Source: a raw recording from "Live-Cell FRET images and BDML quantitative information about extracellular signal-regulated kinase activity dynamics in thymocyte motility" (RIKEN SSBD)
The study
Two-photon time-lapse imaging of mouse T-lineage cells carrying a nuclear ERK biosensor (Lck-EKAREV-NLS), in a lymph node, an explanted thymic lobe and thymic slices. In overlay experiments, sorted thymocytes, with or without pretreatment with the MEK inhibitor U0126, were seeded onto unlabelled C57BL/6 thymic slices.

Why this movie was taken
It is one of several untreated control recordings of CD4/CD8 double-positive thymocytes in the cortex; inhibitor recordings were made on other dates. The archive lists double-positive cells, but the raw file is named CD8, so cell type is slightly uncertain. Green is CFP + FRET channels, magenta red-channel autofluorescence, blue probably collagen second harmonic (channel identities inferred). Labelled thymocytes are few, sometimes dim, smooth green discs about 5-7 µm across. Most signal is thought to be host autofluorescence: white or magenta bodies (dendritic cells according to the paper) and small green specks or granular clusters. Colour and brightness do not report ERK activity. Each frame is a maximum projection of 11 planes 3 µm apart, so cells can enter or leave in depth. Field 127 µm; 60 frames about 34.8 s apart, over 34.2 min. Contrast is fixed; tissue and focus drift are uncorrected.

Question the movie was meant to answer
How, if at all, do untreated double-positive thymocytes move in the cortex, as a comparison for inhibitor-treated cells?

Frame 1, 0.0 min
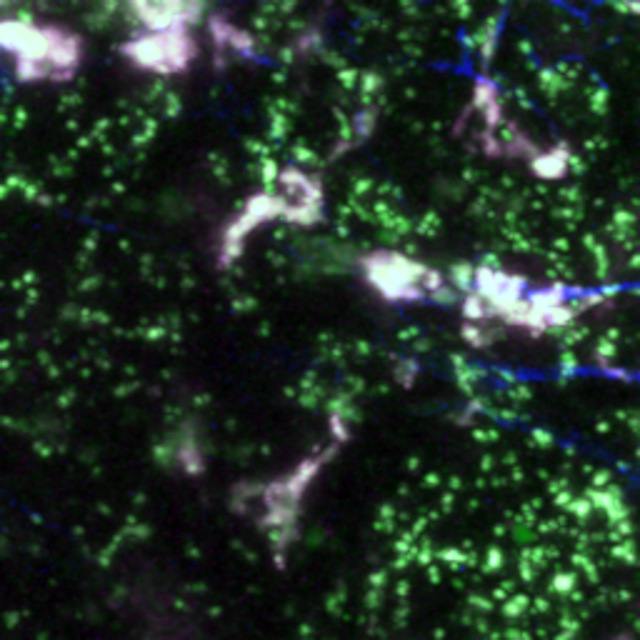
The cortex of a thymic slice is a packed meshwork of epithelial cells filled with unlabelled host thymocytes, and the few seeded cells must squeeze through it. From other work, double-positive thymocytes crawl here in a largely random walk, at about 6-8 µm/min before positive selection (PMC4528182), sampling self-peptide-MHC on stromal cells. Too weak a TCR signal ends in death, while a suitable one supports positive selection, partly through ERK, and can alter motility. This untreated recording sets the baseline for MEK-inhibited cells; it tracks nuclei, since the biosensor is nuclear and its brightness here does not report ERK activity.

At the start, the host tissue dominates. Large autofluorescent cells extend branched processes or sit as compact bodies, two of them along a probable collagen strand. The paper calls them dendritic cells, but phagocytic macrophages, abundant in the cortex (PMC9373726), could look similar. Small autofluorescent granules, perhaps lysosomal or lipofuscin-like deposits in stromal cells or phagocytes, cluster most densely in one corner. The dark spaces between are probably filled with unlabelled thymocytes.

The likeliest seeded thymocytes are two small, smooth discs, one inside the dense granule cluster and one beside the lower branched cell; fainter discs may lie deeper. One frame cannot show whether any of them is migrating.

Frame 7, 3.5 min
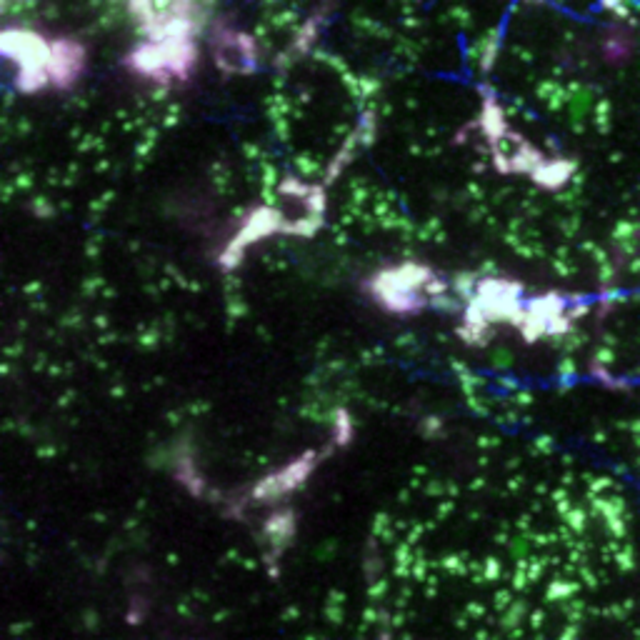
The seeded thymocytes differ in behaviour: at least one crawls through the cortex while others barely move. A nucleus that came into view near the upper-right branched cell at about 1.2-1.7 min advances steadily past the granules at roughly 4 µm/min and is elongated by 3.5 min, probably as the cell squeezes through the packed stroma. This matches known crawling motility, though it is slower than the 6-8 µm/min reported for pre-selection thymocytes (PMC4528182). By contrast, after allowing for slight tissue drift, the disc in the granule cluster has shifted only about 1 µm and the one by the lower branched cell about 3 µm. They may be paused in stromal contact, confined or unhealthy.

Another small disc, above the autofluorescent cell near the collagen, fades by about 2.3 min. One emerges faintly below the neighbouring cluster at 2.3-2.9 min and is clear, about 4 µm further along, at 3.5 min. Both probably changed depth, and no path links them.

The host cells are also active: the lower branched cell loses its broad, hollow shape, and a thin process now nearly bridges it to the body beside it. The central branched cell's round gap, partly filled at the start, clears and widens from about 4 to 6 µm. This suggests live process remodelling, though a focus shift may exaggerate it.

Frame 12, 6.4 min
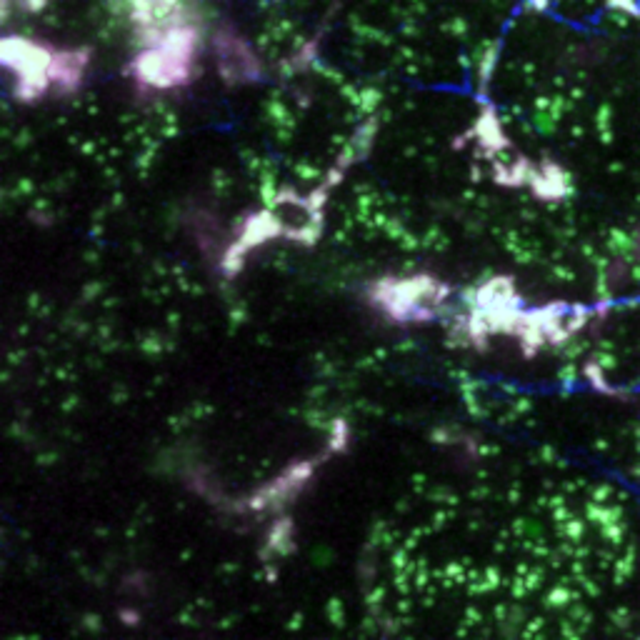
The seeded thymocytes move in stop-and-go fashion, so an immobile nucleus is not necessarily a sick cell. The motile one beside the upper-right branched cell pauses from about 4.1 to 5.2 min, then advances again toward that cell; its nucleus flattens along the path at 5.8 min and shortens by 6.4 min, as expected for squeezing through a gap. Corrected for drift, it covers about 7 µm, averaging roughly 2.5 µm/min.

The disc in the granule cluster holds still until 5.2 min, then appears about 5 µm away at 5.8 min. If this is one cell, it was paused, not unhealthy as I suggested, though another cell changing depth could look the same. The disc by the lower branched cell only drifts with the tissue.

The disc under the collagen-side cluster fades by about 5.2 min, probably leaving the imaged depth or becoming masked. Host-cell outlines also change, but collagen strands changing alongside suggest a focus shift contributes.

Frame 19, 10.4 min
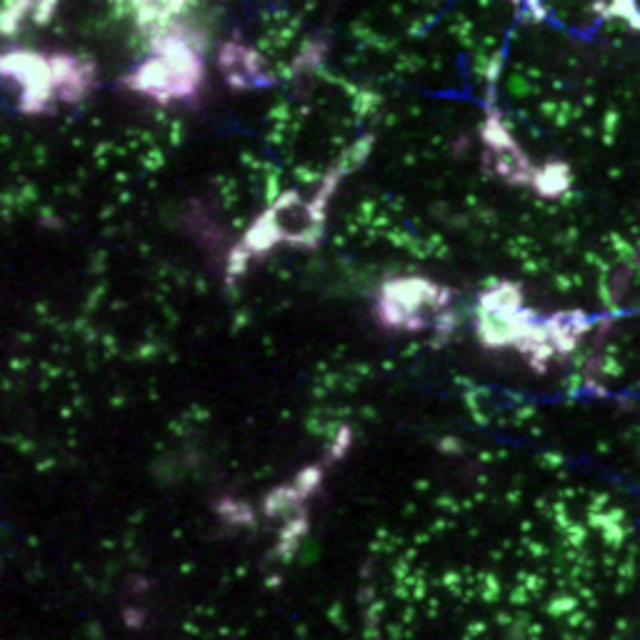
The motile thymocyte keeps crawling in a stop-and-go manner and now passes the upper-right branched cell rather than stopping there. Its nucleus stays put from 6.4 to 7.5 min, though briefly irregular at 7.0 min, then turns and advances about 6-7 µm by 9.3 min (roughly 4 µm/min) to beside the collagen strand. It then slows and rounds up. This fits alternating scanning and crawling, but no lasting contact is visible and collagen guidance is only a guess.

The thymocyte by the lower branched cell, nearly still until now, begins to move. Its nucleus goes about 4 µm away along the cell's tip by 8.7 min, then swings back about 4 µm to reach its short arm by 10.4 min, ending 3-4 µm from where it started relative to the tissue. It may be starting a stromal contact, though depth overlap could mimic one. The thymocyte in the granule cluster also moves: its nucleus creeps about 3 µm between granules, stretches at 9.3 min, and is smeared to a faint streak by 10.4 min, probably as the cell squeezes through a narrow space.

The lower branched cell's long arm breaks into separate bodies, and one end of the upper-right cell becomes compact. Process remodelling is likely, though nearby collagen also dims, so a focus change may contribute.

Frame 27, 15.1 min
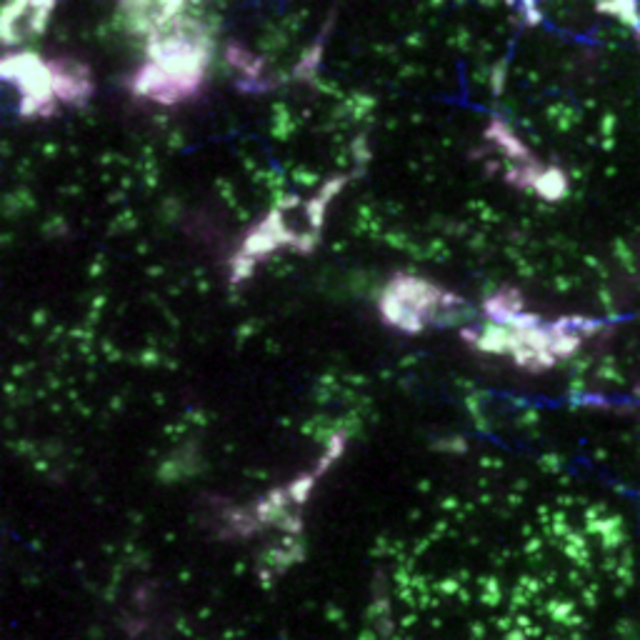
Two of the three traceable thymocytes fade from view, which suggests that cortical crawling also runs in depth, where a projection cannot follow it. The motile cell hardly moves beside the collagen strand from 10.4 to 12.2 min, extending its pause. Its nucleus stretches at 12.2 min, then dims while hovering within 2-3 µm, and is only a sliver at the strand by 15.1 min. The cell by the lower branched cell becomes progressively covered from 11.0 min and is lost after 12.2 min at that cell's short arm, so it either went deeper or lies masked there. Their staggered loss amid persistent granules favours independent movement, although focus drift could contribute; fading need not mean death.

The thymocyte in the granule cluster crawls on, if the nucleus seen is the same one. It reappears elongated at 11.0 min, nearly 6 µm from its place at 9.9 min (about 5 µm/min), waits there until 12.8 min, then shifts back about 5 µm by 15.1 min, becoming dim. This is the same stop-and-go pattern in a second cell.

The host cells probably keep remodelling their processes. The central branched cell's far arm thins and bends, but its round gap, wide enough for a nucleus or an enclosed unlabelled thymocyte, stays about 6 µm across. The collagen-side cell loses much of its upper lobe and extends a short protrusion toward its rounded neighbour, though changing focus may exaggerate this.

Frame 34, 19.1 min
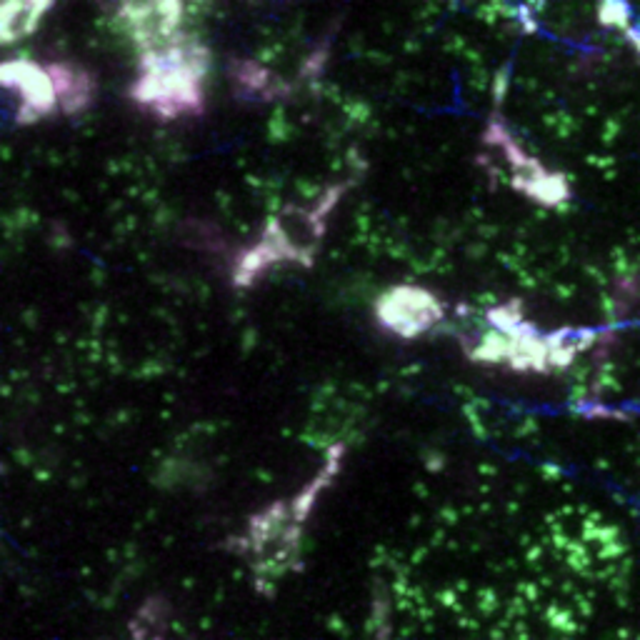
A probable seeded thymocyte comes into view beside the lower branched cell's body, evidence that cortical cells also move through depth or behind host processes. Its dim, smooth nucleus appears by 15.7 min, stays alongside until 17.4 min, then shifts about 2-3 µm to overlap the cell's edge by 18.0-19.1 min. This could be a brief scanning contact, but depth overlap could mimic one. It appears about 2 µm from where the earlier cell faded, so it may be that same cell, still near this host cell after about 3 min out of sight. The nucleus in the granule cluster shrinks to a small spot and is lost by about 18 min. A small pale body under the collagen-side cluster also moves about 5 µm and rounds up; its mixed autofluorescence leaves its identity open.

The host cells keep reshaping. The lower branched cell draws in its side process into a compact mesh. The rounded collagen-side cell smooths, and its protrusion is reduced to a separate bead by 17.4 min, probably by retraction or pinching. The central cell keeps its gap at about 6 µm, as if its arms enclosed a persistent unlabelled thymocyte.

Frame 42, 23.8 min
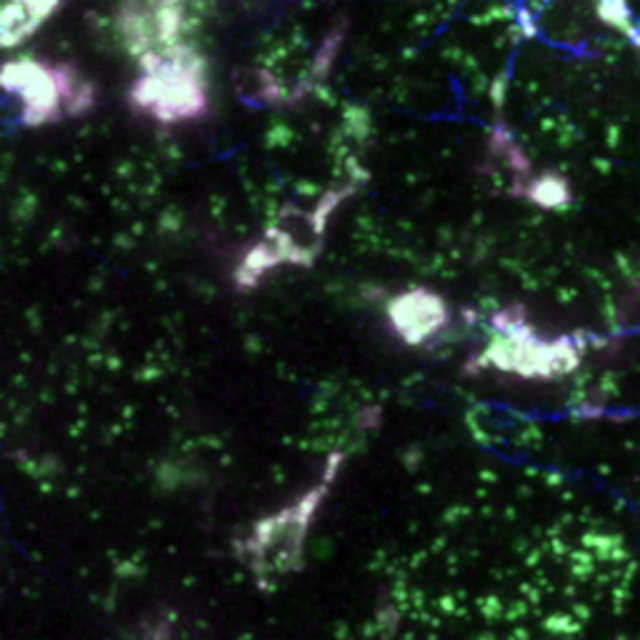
The probable seeded thymocyte beside the lower branched cell ends its apparent contact. Its dim, smooth nucleus overlaps that cell's edge until about 22 min, then separates and by 23.8 min lies about 2-3 µm further out, with little tissue drift. A close association of several minutes followed by departure fits stop-and-go scanning, although depth overlap still cannot be excluded. A dim, smooth disc is again visible in the granule cluster from 20.3 min and barely moves; it may be the earlier cell or another. The pale body below the collagen-side cluster creeps another 5 µm or so (about 1 µm/min) while dimming, so it is probably a motile cell, but of unknown type.

The upper-right branched cell probably retracts or pinches a process: the loop beside its compact end disappears by 20.9 min, and the connecting neck then thins until a nearly isolated round body remains. Nearby collagen stays visible, so simple signal loss is unlikely, but a depth change could hide the neck. The rounded collagen-side cell becomes angular and shifts slightly toward its neighbour. The central cell keeps its gap, consistent with arms surrounding a persistent unlabelled cell.

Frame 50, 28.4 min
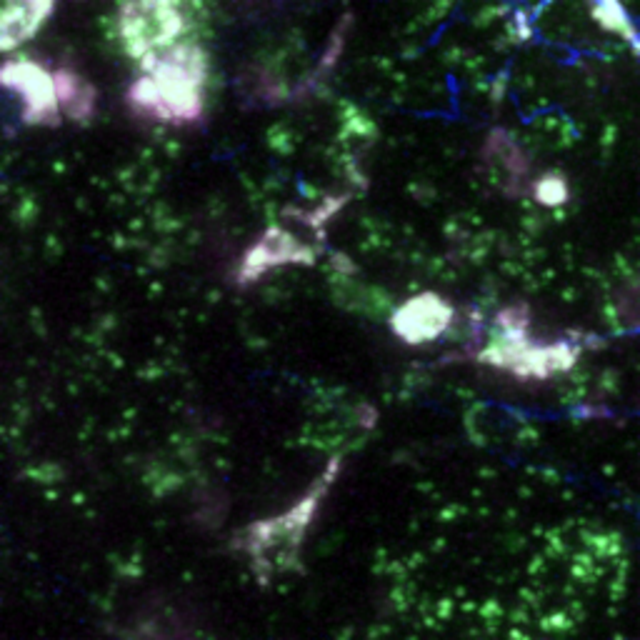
The traceable thymocyte pauses, then starts to crawl away. Its dim nucleus stays just outside the lower branched cell until about 26.7 min, then stretches into a dim streak and by 28.4 min has moved nearly 3 µm farther out, so departure from that cell was followed by a pause of about 3 min before crawling resumed. The dimming probably reflects squeezing or movement in depth.

The other active object is probably a host cell. A pale, mixed-signal body beside the rounded collagen-side cell holds still until 24.3 min, then travels about 8 µm toward the central branched cell (roughly 2 µm/min). A broad, granular area brightens behind it. This could be one cell or process advancing with a granule-filled inclusion at its front, or two cells; its texture and size argue against a single labelled nucleus.

The central cell's arm thins to beads while its gap stays 5-6 µm wide, consistent with flexible processes around an enclosed cell. The upper-right round body's last visible link fades, perhaps completing a separation, but nearby collagen also changes pattern, so a focus shift is now a stronger alternative.

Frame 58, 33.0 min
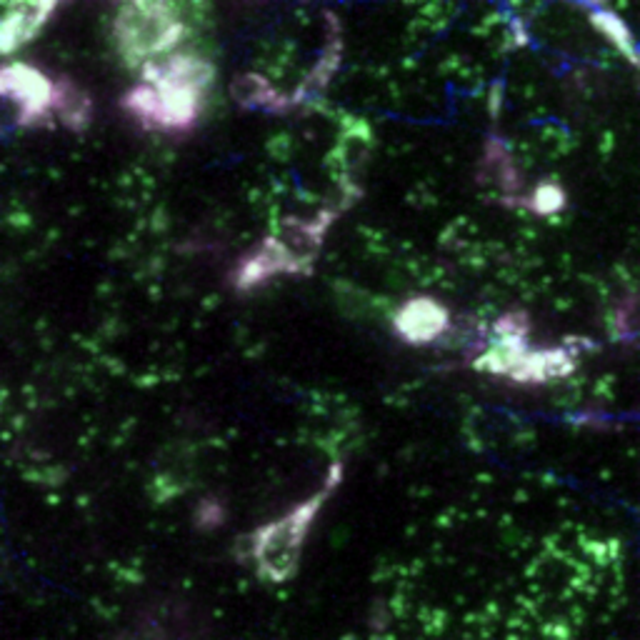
The thymocyte that left the lower branched cell completes a short crawl, then slows. Its small, smooth nucleus is distinct again by 29.6 min, about 3 µm beyond its place at 28.4 min (roughly 3 µm/min), so its earlier fading was not death. It then lingers and slips back about 2 µm by 33.0 min, without touching the cell. Another dim disc persists within the granule cluster, and a very faint one near the rounded collagen-side cell is too uncertain to track. Untreated cells here therefore vary from nearly stationary to crawling, but too few remain visible for a population speed.

The upper-right round body is joined to its pale neighbour by a thin process by 30.7 min, so it had not clearly separated: the link was probably hidden or temporarily very thin. The central cell's arm becomes continuous, but its gap shrinks to about 4-5 µm by 31.9-33.0 min and beaded material partly fills it, while the lower branched cell forms a smooth rim around its own. Processes flexing around unlabelled cells could do this, as could a focus shift. The pale travelling body reaches the central cell's edge and fades by about 30 min while the granular area behind it stays, favouring two separate objects.

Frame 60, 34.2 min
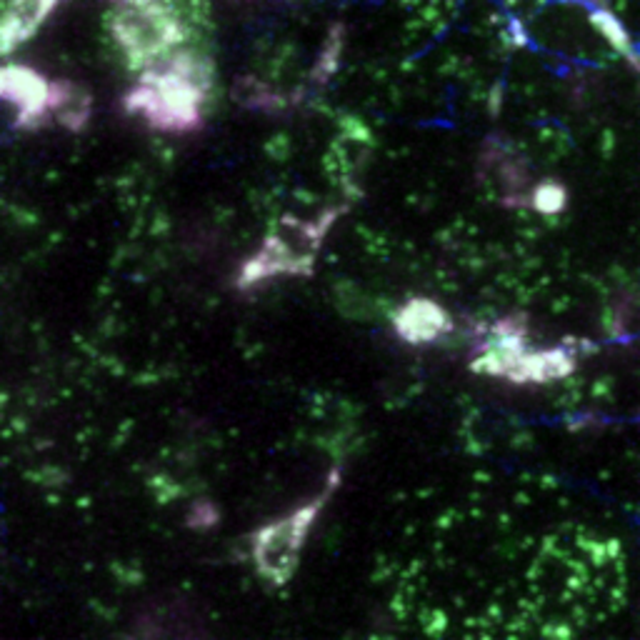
The remaining seeded thymocytes end the recording nearly stationary. The nucleus beside the lower branched cell dims and narrows by 34.2 min, shifting at most 1-2 µm back toward that cell, while the disc in the granule cluster stays within a similar distance and also dims. This fits a pause in stop-and-go scanning, though just over a minute cannot distinguish pausing from arrest. The very faint disc near the rounded collagen-side cell is lost, probably in depth.

The central cell's arm thins and its gap loses part of its rim, while the lower branched cell shows a fine side process. These may be flexible processes around unlabelled thymocytes, but collagen strands change alongside, so a focus shift probably contributes.

Overall, one untreated thymocyte crawled at about 4-5 µm/min between pauses. The nuclei in the granule cluster and beside the lower branched cell made shorter bursts of about 5-6 µm between long pauses. That supports intermittent, variable motility as a baseline, but not a population speed or a role for ERK.

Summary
In the thymic cortex, double-positive thymocytes crawl through a packed epithelial meshwork and, from other work, sample self-peptide-MHC on stromal cells. Here only a few probable seeded thymocytes were traceable, by nuclear biosensor. One appeared near the upper-right branched cell at 1.2-1.7 min, advanced at about 4 µm/min, paused at 4.1-5.2 and 6.4-7.5 min, then moved 6-7 µm by 9.3 min. It stopped beside collagen and dimmed to a sliver by 15.1 min, probably in depth. The nucleus beside the lower branched cell reached its short arm at 10.4 min and was lost after 12.2 min. Probably the same one reappeared about 2 µm away at 15.7 min, overlapped the cell's edge until about 22 min, separated, and crawled about 6 µm off between 26.7 and 29.6 min before lingering. A nucleus in the granule cluster jumped about 5 µm at 5.2-5.8 min and moved nearly 6 µm at 9.9-11.0 min; after a loss at about 18 min, a dim disc there from 20.3 min may be another cell. Host autofluorescent cells were probably reshaping: the upper-right cell became compact, and the central cell's gap stayed about 6 µm wide until it shrank late. Focus changes exaggerate some of this.

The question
The movie answers partly. Untreated thymocytes can crawl here, in bursts: one nucleus alternated advances of about 4-5 µm/min with pauses of a minute or more (1.7-9.3 min; it is visible beside the upper-right cell at 6.4 min). Two others made bursts of about 5-6 µm between longer pauses, one in the granule cluster and one beside the lower branched cell (28.4 min). These speeds are below the 6-8 µm/min reported for pre-selection thymocytes (PMC4528182), but movement in depth is not counted. The movie gives no population speed or directional pattern, because few cells were traceable, they left in depth, and the tissue itself drifted 7-9 µm, unevenly, which limits small displacements to about 1 µm. Cell type is slightly uncertain, and without inhibitor-treated cells it shows nothing about ERK.

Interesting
1. The upper-right branched cell changes from an arm ending in a compact body (0.0 min) to a nearly isolated round body about 6 µm wide (28.4 min), with a thin link visible again at 34.2 min. It could be process retraction, early death or an engulfed inclusion. Confidence is moderate for the shape change and low for the cause. Test with a membrane label, a caspase reporter and full z-stacks.

2. The central cell's gap clears and widens from about 4 to 6 µm by 3.5 min, holds that size for most of the movie, then shrinks to 4-5 µm and loses part of its rim (33.0, 34.2 min); the lower cell forms a similar rim by 34.2 min. These arms may enclose unlabelled thymocytes, for contact or engulfment. Confidence is low to moderate. Test by labelling host thymocytes and CD11c or macrophage cells.

3. Late in the movie, granules surround dark spaces within the dense cluster and in the large cell at the upper left (34.2 min). They may be cytoplasmic deposits around a nucleus, or granules in stroma around thymocytes. Confidence is low. Test with lysosomal, nuclear and keratin stains.

